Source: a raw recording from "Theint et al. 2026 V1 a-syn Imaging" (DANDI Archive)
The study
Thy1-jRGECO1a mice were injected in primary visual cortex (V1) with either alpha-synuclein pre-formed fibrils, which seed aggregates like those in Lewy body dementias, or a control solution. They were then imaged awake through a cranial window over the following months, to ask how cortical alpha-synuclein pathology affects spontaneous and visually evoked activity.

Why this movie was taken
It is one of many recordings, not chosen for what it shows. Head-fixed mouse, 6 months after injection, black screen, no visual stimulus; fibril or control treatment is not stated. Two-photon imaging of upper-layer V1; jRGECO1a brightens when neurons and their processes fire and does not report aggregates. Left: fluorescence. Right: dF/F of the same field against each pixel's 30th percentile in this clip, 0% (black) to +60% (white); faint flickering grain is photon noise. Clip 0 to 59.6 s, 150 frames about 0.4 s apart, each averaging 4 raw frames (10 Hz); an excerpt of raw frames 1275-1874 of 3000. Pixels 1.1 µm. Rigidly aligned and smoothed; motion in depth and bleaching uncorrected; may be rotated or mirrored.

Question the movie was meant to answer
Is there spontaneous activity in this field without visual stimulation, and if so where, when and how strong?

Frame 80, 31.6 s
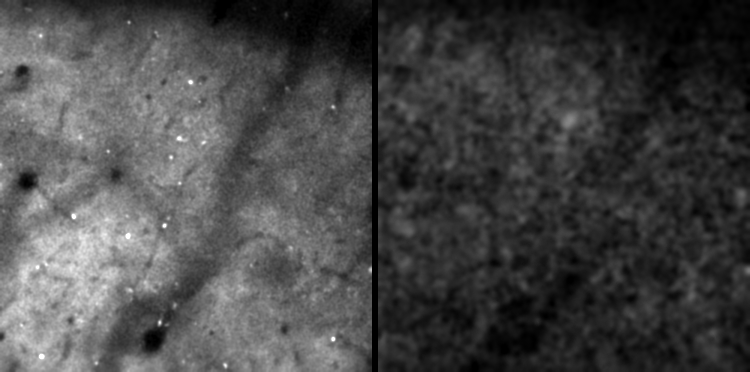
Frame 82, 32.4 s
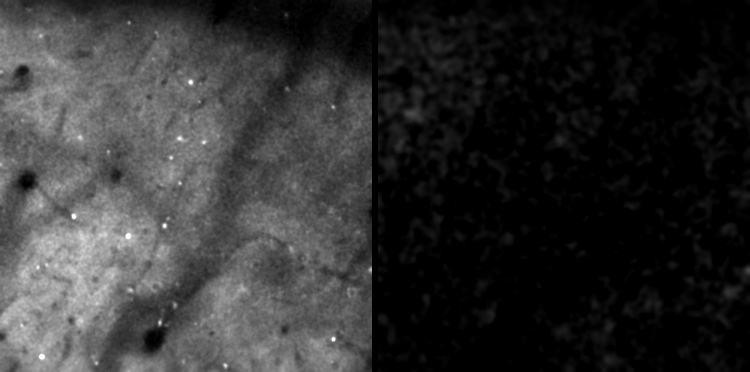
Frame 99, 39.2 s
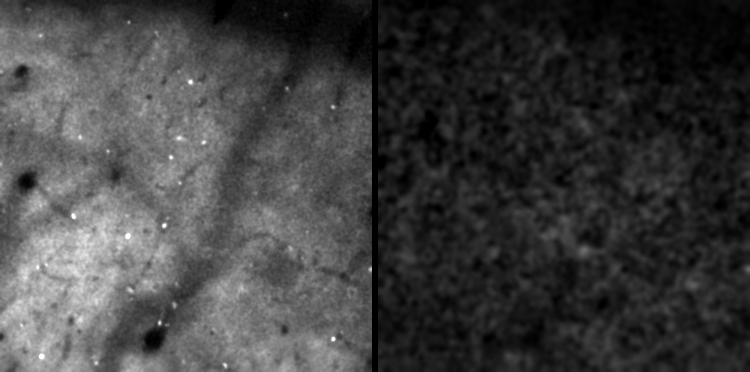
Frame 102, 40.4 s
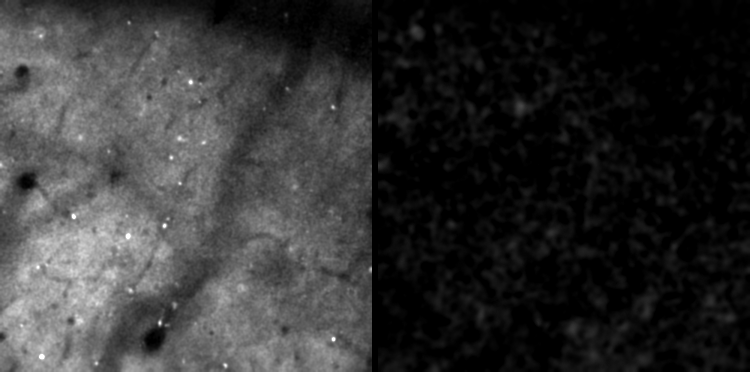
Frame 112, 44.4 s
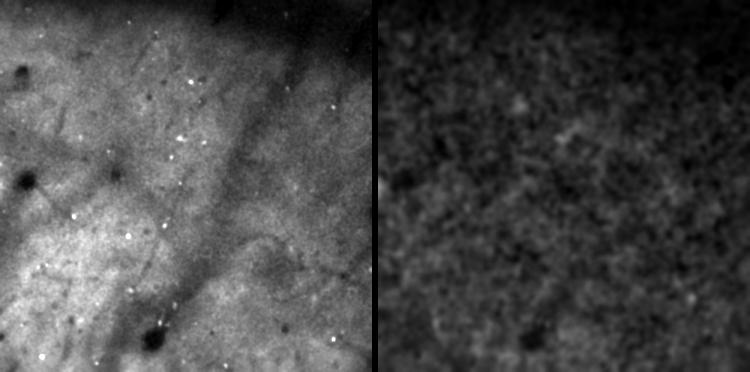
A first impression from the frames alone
Broad neuropil rises may start on one side of the field and end on the other over a few seconds. Seen in frames: in four episodes the haze seems strongest first in the half with the large penetrating vessel and arched vessel, and last around the upper penetrating vessels. These are 28.8 s then 31.6-32.4 s; 38.8-39.2 s then 40.4 s; 44.0-44.8 s then 45.6-47.6 s; and 57.6 s then 59.6 s. The notes call the rises nearly uniform and treat the leftover haze as an isolated gradient. Known: slow propagating activity occurs in cortex. Inference: this could be a slow front, two neuropil zones with different inputs recruited in a fixed order, or relaxing tissue tilt. The order is judged by eye from sampled frames; 25.2-26.0 s and 48.4-49.6 s do not clearly follow it.

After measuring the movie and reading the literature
Cortical haze rises together; one vessel shadow dims later
In an awake mouse's visual cortex the background glow rises almost simultaneously across the field rather than sweeping through it, and in this one recording the strip beneath an out-of-focus vessel dims one to two seconds later; whether that explains the faint side-to-side order is unproven.

The deciding tests, a static label and the full 3000 raw frames, could not be run. Without a chosen axis, the suspected order is not significant in this movie (p=0.093).

The first reader thought that broad neuropil brightenings start on the side of the large vessel and end near the upper vessels over seconds. The rises are in fact nearly simultaneous: in 6 of 6 movies, opposite sides of the field differ by no more than 0.04 s in peak timing on any of 12 axes. Artificial fronts of 0.4 to 1.6 s were recovered in the main movie, so a dominant front taking seconds would have been seen.

What the eye caught is a small second pattern, a top-against-bottom weighting that is well above photon noise. On the reader's axis it goes from bottom-weighted before a rise to top-weighted after it (p=0.046). Yet only 1 of 4 named episodes fits clearly, and it is two pulses with different shapes. The top is later in 6 of 9 rises. Another recording of this mouse at the same age shows the order (9 of 12 rises; direction-free p=0.007); one at 4 months and three other mice do not.

A firmer finding, in this movie only, is a strip that follows an out-of-focus vessel and dims against its flanks about 1.6 s after activity, by roughly 1.7% for a 10% rise. None of 120 displaced copies of the strip did so. The delay and shape suggest haemodynamic occlusion, which PMC12119086 documents with GFP, but dilation was not resolved and the mechanism is untested.

Occlusion may feed the apparent order, because the shadow is widest at the bottom: removing its trace halves the order. Against this, a delayed global signal also reduces it, the strip effect is found in 1 of 6 movies, and rec_16236009 has the order without it. I therefore put occlusion as a material contributor at about 40%, level with successive pulses that weight neuropil zones differently. Tilt finds little support, but the puncta test is weak.

Averaging and alignment cannot create a 1-2 s delay; the dF/F display floor and sparse frame sampling can make a small imbalance look like a sweep, and a one-minute excerpt leaves chance open. Coherent V1 neuropil is known (PMC5519560). The source paper could not be opened, and treatment is not stated, so nothing here bears on synuclein.

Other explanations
1. Neuropil zones weighted differently by successive pulses, without a front (about 40% as the main cause of the order; compatible with occlusion). For: gradient far above photon noise; 44.4 s and 46.8 s differ; order without a sharp shadow effect in rec_16236009. Against: 1 of 4 named episodes clear, 6 of 9 rises; direction-free p=0.093 here.
2. Chance or selected axis (about 15%). For: direction-free p=0.093; four episodes picked by eye. Against: same axis in rec_16236009.
3. Slow travelling front (about 3%). For: slow-band plane -0.22 s per field, same sign in both halves. Against: not significant here (p=0.10, though p=0.006 in rec_16236009); near-zero peak lag on all 12 axes with a working positive control.
4. Tilt or depth drift (about 5%). Against: puncta contrast vs neuropil contrast r=-0.01; structural similarity r=0.09 and 0.06; shifts |r|<=0.03. Weak test: 5 stable top puncta, calcium-sensitive label. Puncta mean did correlate with the global signal, r=-0.45, unexplained.
5. Scan order: rows span up to 0.1 s, so it could make the tiny patch lags, not a bias lasting 2 s (inference).

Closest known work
Nearest: PMC12119086 (opened, passages). Two-photon GFP in mouse cortex including V1 shows haemodynamic occlusion comparable to activity-sensor signals, spatially uneven, sometimes shaped like a vessel just above the plane. Same: vessel-shaped brightness change. Differs: inert green GFP with behavioural or visual events; here red jRGECO1a and spontaneous rises. Left as new: at most one red-indicator example with its timing.
PMC5519560 (opened, passages): V1 neuropil noise correlations coherent to at least 200 µm. Same: near-uniform neuropil. Differs: visually driven trials, OGB/GCaMP6s, no lag order in passages read.
PMC6181368 (opened): Thy1-jRGECO1a half-decay about 110-180 ms in cells, so a seconds-long bias is unlikely to be indicator decay.
PMC8643497 (opened): fibril model, increased synchrony of L2/3 somatosensory neurons; no neuropil order in passages read.
PMC10991327 (opened, a check, only reference-list passages returned; abstract): traveling waves by cell type; no within-field comparison seen.
PMC12160389, PMC8632658 (not opened): spontaneous dynamics in developing ferret visual cortex; waves in barrel cortex.

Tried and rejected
Duplicated frames and saturation: none of note (minimum frame difference 3.55; 0.05% saturated). Lag maps: no front. Slow-band phase planes: not significant here. Tilt and motion: no link to the contrast. In-plane lumen area: too weak to show dilation. Distance profile: +1.6 s slope -0.19 in the band, -0.08 within 10 px on the right, slightly positive beyond 25 px; upper-left uneven, -0.05 to +0.04. Occlusion as the whole explanation: rejected on the 1 of 6 count and the weak specificity in a check. Two scripts failed and were redone.

